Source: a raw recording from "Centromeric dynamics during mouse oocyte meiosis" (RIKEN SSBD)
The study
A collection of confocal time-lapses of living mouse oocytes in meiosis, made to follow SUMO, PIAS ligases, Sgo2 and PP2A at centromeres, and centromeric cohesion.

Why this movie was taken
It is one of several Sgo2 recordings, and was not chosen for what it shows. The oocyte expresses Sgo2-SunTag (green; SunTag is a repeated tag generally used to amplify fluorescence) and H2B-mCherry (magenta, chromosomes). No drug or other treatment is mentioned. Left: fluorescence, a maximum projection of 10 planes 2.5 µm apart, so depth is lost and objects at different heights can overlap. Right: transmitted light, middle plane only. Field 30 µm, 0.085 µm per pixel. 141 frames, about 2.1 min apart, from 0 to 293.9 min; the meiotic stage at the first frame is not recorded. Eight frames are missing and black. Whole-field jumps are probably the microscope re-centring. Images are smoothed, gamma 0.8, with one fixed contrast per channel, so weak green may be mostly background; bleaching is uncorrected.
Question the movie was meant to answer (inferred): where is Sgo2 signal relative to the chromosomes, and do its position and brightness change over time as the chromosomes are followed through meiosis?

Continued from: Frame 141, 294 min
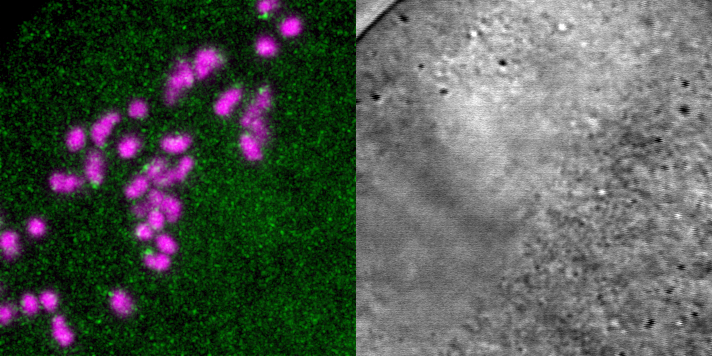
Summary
In meiosis I, the oocyte separates homologues by removing arm cohesin. In other work, Sgo2-PP2A protects centromeric Rec8 so that sister chromatids stay joined until anaphase II; without Sgo2, sisters fall apart at anaphase I (PMC5612927). Here the bivalents stayed intact until 40 min, probably at metaphase I on a tilted spindle. Homologues separated from about 44 min, formed two sets 5 µm apart by 50 min and were about 13 µm apart by 57 min, while a furrow narrowed around the first polar body. Complete sealing was not visible. The retained chromosomes clustered by about 71-90 min without forming a round nucleus, then dispersed from about 115-128 min, presumably as a second spindle formed. From 145 to 166 min they scattered along a lengthening granule-poor zone, and one joined pair came apart at 172-174 min. A loose band at 168-181 min, a row at 277 min and a column at 288-294 min were partial groupings, and the first two came apart. The recording ended with condensed, unaligned chromosomes and no ordinary anaphase II.

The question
The movie answers this largely. Position is fairly clear: Sgo2-SunTag marked some bivalent tips at 0-40 min, and later the tips, edges or junctions of chromosomes, fitting near-terminal centromeres. No centromere marker confirms this. Brightness changed in three steps. Foci fell from about 30 detectable at 36-38 min to 6 at 48 min, and none was convincing at 50-90 min. They returned tentatively at 128 min, became distinct from 130 min and were brightest at about 166-185 min. They then faded slowly, by about 40% at 294 min. The cytoplasmic signal rose throughout, so bleaching does not explain the loss and rising expression alone does not explain the abrupt return. Three other oocytes of the series also lost their foci at anaphase I, and two were followed long enough to show the foci return. Loss of bound reporter and reloading is therefore likely, though exchange was not measured.

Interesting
1. From 166 min several isolated bodies carry only 2-3% of the H2B signal, against 5% for an average dyad, and two equal bodies that had moved as one parted at 174 min and drifted to about 4.5 µm apart. Some sisters have probably separated early despite centromeric Sgo2, perhaps because protection failed. Moderate confidence: depth and overlap affect the signal, and counts of bodies are unreliable because arms splay. Chromosome spreads with kinetochore and Rec8 labelling, alongside H2B-only controls, would test this.

2. Chromosomes form short-lived bands, rows and columns but no lasting plate. The failure to align is fairly certain; its cause is not. Removing Rec8 from mouse eggs makes chromatids scatter through the spindle in a similar way (PMC9858517), but unstable attachments, poorly focused poles or imaging stress could contribute. Another oocyte of the series scatters too, so the cause may lie in the shared conditions or reporter. Imaging tubulin and poles in three dimensions, cold-stable microtubule assays and low-light or uninjected controls would separate these.

3. Sgo2-SunTag leaves centromeres as homologues part and returns in probable meiosis II. Spermatocytes also lose Sgo2 at the end of meiosis I and reload it (PMC2652116), but native Sgo2 in fixed oocytes stayed beside kinetochores through telophase I (PMC8629431), so the tagged protein may leave earlier or a residual pool may be too faint here. The pattern is clear, the mechanism uncertain. Endogenous Sgo2 staining at timed stages, and photobleaching or photoconversion with a centromere marker, would test exchange.

